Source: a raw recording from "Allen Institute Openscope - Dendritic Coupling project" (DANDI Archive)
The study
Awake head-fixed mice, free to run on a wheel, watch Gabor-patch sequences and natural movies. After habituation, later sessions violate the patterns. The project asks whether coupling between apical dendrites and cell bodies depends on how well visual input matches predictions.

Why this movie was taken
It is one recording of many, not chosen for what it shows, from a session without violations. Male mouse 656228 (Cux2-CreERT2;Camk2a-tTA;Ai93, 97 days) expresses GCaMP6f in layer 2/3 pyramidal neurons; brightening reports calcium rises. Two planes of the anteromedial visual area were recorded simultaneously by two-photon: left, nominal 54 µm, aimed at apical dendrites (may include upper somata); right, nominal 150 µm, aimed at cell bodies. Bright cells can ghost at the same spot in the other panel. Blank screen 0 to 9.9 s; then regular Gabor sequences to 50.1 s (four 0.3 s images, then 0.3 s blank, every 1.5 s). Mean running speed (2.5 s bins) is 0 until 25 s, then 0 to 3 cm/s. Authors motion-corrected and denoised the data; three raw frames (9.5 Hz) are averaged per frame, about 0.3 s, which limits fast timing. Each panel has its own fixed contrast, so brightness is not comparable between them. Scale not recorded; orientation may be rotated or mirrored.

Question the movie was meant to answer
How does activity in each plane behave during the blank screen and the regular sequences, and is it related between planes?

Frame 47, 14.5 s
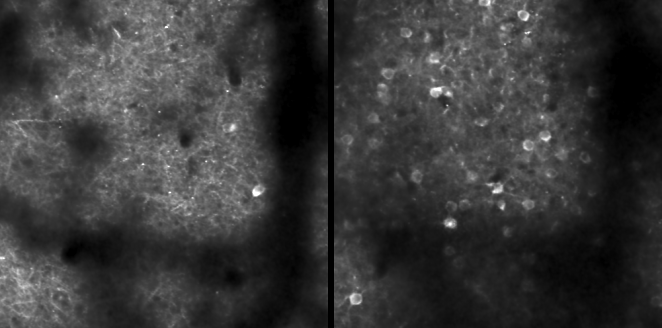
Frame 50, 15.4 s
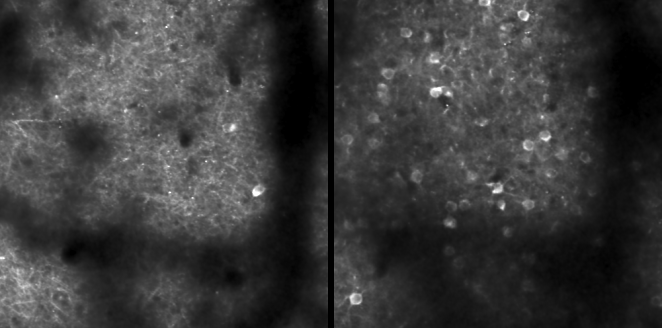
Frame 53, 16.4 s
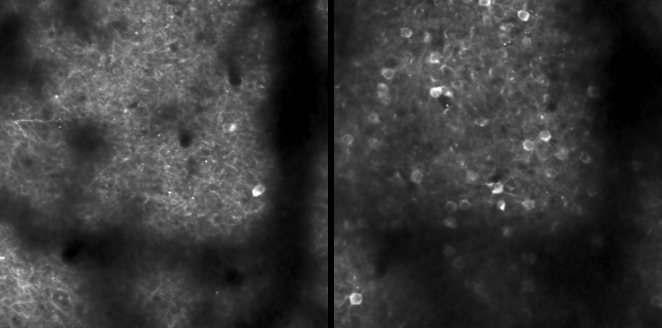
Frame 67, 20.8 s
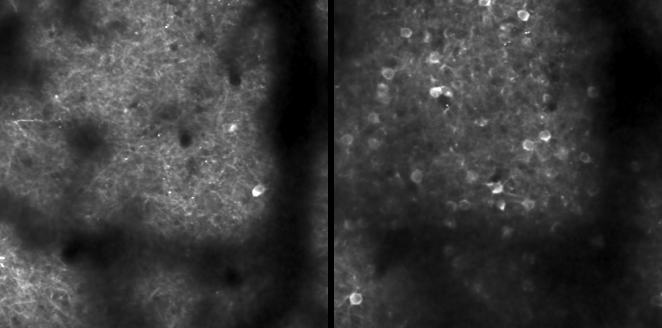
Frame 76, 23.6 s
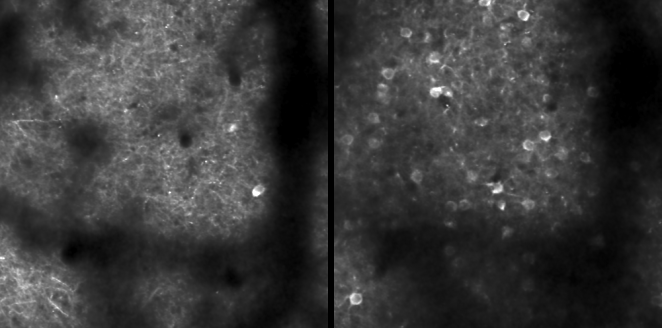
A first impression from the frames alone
A shallow branch point joins three large somatic bursts but not a small fourth, and lights late in the third. Seen: the branch point glows with the bursts at 14.5, 25.5 and 35.3 s and stays dark at 39.4 s. In the third, the soma climbs from about 33.7 s and is already bright at 34.4 s, while the fork fills only at 35.3 s with a second somatic rise. Established: weak back-propagation can fail before distal branches. Inference: if this is one cell, its tuft may be invaded only by strong firing or when coincident apical input arrives. Somatic amplitude alone may not explain it, because the soma was near solid before the fork lit.

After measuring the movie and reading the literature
A firing neuron's upper branch lights up late
In an awake mouse, one nerve cell body glowed with activity for about a second before a branch near the brain surface suddenly lit; the two fired together again 12 days later, so they are probably one cell whose activity does not always reach its upper branch, although this delay was seen in only one of six bursts.

This is one cell body and one fork. No trace, spike recording or raw full session was available, so identity is inferred and the cause is untested.

Seen: the deep cell body has four calcium events in the main movie. The shallow branch point brightens in the first three and not in the small fourth. In the first two mainly the branch point lights; the whole fork lights only in the third. There the soma peaks at 34.7 s while the branch point shows only a faint rise (0.054 against 0.400). At 35.3 s the soma is at 0.378, the branch point jumps to 0.348 and the limbs follow. The image does not shift or change focus across these frames.

One cell is likely. Twelve days later the re-found pair bursts together in 3 of 3 bursts, with r about 0.9. Two structures that also rise with the third burst join none of those three. Against this, one of them outranks the soma in the main movie, and the whole fork without the third burst correlates no better than chance shifts; only the branch point does. A movie from two days earlier has no somatic burst and cannot test it.

Somatic level alone does not explain the branch. With the decay removed, estimated somatic drive is about equal at 34.7 s (0.251) and 35.3 s (0.224), yet the branch point differs sixfold. In the second burst the soma also stays high for about a second after the branch point has returned to baseline. In the later movie a simple linear drive fits well (r 0.93) and all three bursts fill promptly. So late filling is 1 of 6 bursts, and bright soma with dark branch is 2 of 6.

Processing: averaging three raw frames blurs 0.3 s, less than the roughly 0.9 s delay, so it could not create it. Denoising is unlikely to have hidden the branch then, because the soma's faint ghost was visible in the same plane and frames. In the fourth event that ghost is absent, so that failure is insecure. Slow drift may dim the limbs in early bursts. A 50 s excerpt gives too few events for a rate.

Known work already reports somatic events that fail to reach the tuft in layer 5 and layer 2/3 branches that need bursts or input in slices. What is left as new is a probable same-cell layer 2/3 example in an awake mouse, changing inside one burst. A switch to faster spikes is as good an account as apical input. The full session in raw frames, with a structural trace, would decide.

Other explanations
1. Firing pattern alone (slow spikes, then a high-frequency burst), about 0.45: fits the dip and re-rise. Equal calcium drive at f111 and f113 does not exclude it, because spike intervals are not visible.

2. Apical or network input coinciding with soma firing, about 0.3. Of 105 shallow peaks, 7-8 are active at f112-114, but 7-9 are also active at f81-83 in the second burst, when the upper limbs stay dark. Undecided.

3. Fork owned by another cell, or limbs from another cell, about 0.1. Deep structures (483,13) and (460,29) rise at f113-114, but show 0 of 3 of the fork's bursts in rec_15985030; limbs there follow the soma at r 0.83. Cells outside the two planes cannot be excluded.

4. Focus change or denoising, about 0.1 for late filling. Texture is stable and the soma's own ghost in the shallow plane already reads 0.032-0.047 at f110-112, so weak signal was passing then. For event 4 the risk is higher: the ghost reads 0.001 at f126 and 0.0025 at f47, so weak signals may be lost there. Drift may explain dim limbs in bursts 1-2.

5. Crosstalk: the ghost sits at the soma's position, not at the fork; no soma lies under the fork. Rejected.

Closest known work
Nearest: PMC6974354 (opened, passages). Awake mouse V1 layer 5: about 40% of somatic transients attenuate before the tuft, more when small; attributed to low-frequency back-propagating spikes, with bursts or apical input giving coupled events. Same: soma active without tuft. Left as new: a layer 2/3 example in area AM, with the change inside one burst; not seen in the passages I read.

PMC8979587 (opened, passages): layer 2/3 slices; some apical branches show little calcium from back-propagated spikes until bursts or glutamate recruit them. Not in vivo.

PMC6821494 (opened, passages): same-cell soma and dendrite imaging of layer 2/3 in behaving mice; most events global, isolated dendritic events rare. It stresses dendrite without soma, the reverse.

PMC13050696 (opened, passages): review of unreliable back-propagation.

PMC6740370 (Waters 2003): not openable, title only; tuft calcium in layer 2/3.

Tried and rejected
Deep streak near (479,169) as this soma's trunk: follows bursts 2-3 but not 1 and seems attached to another bright cell. Other deep structures as owners of the fork. Left-edge forked dendrite: peaks later (f115, f121) and not in bursts 1-2, so separate. Somatic drive with linear or power-law transfer as a full account: leaves f111 over-predicted and f113 under-predicted. Stimulus phase: the three onsets differ by hand calculation, not tested. Running is in 2.5 s bins, too coarse.

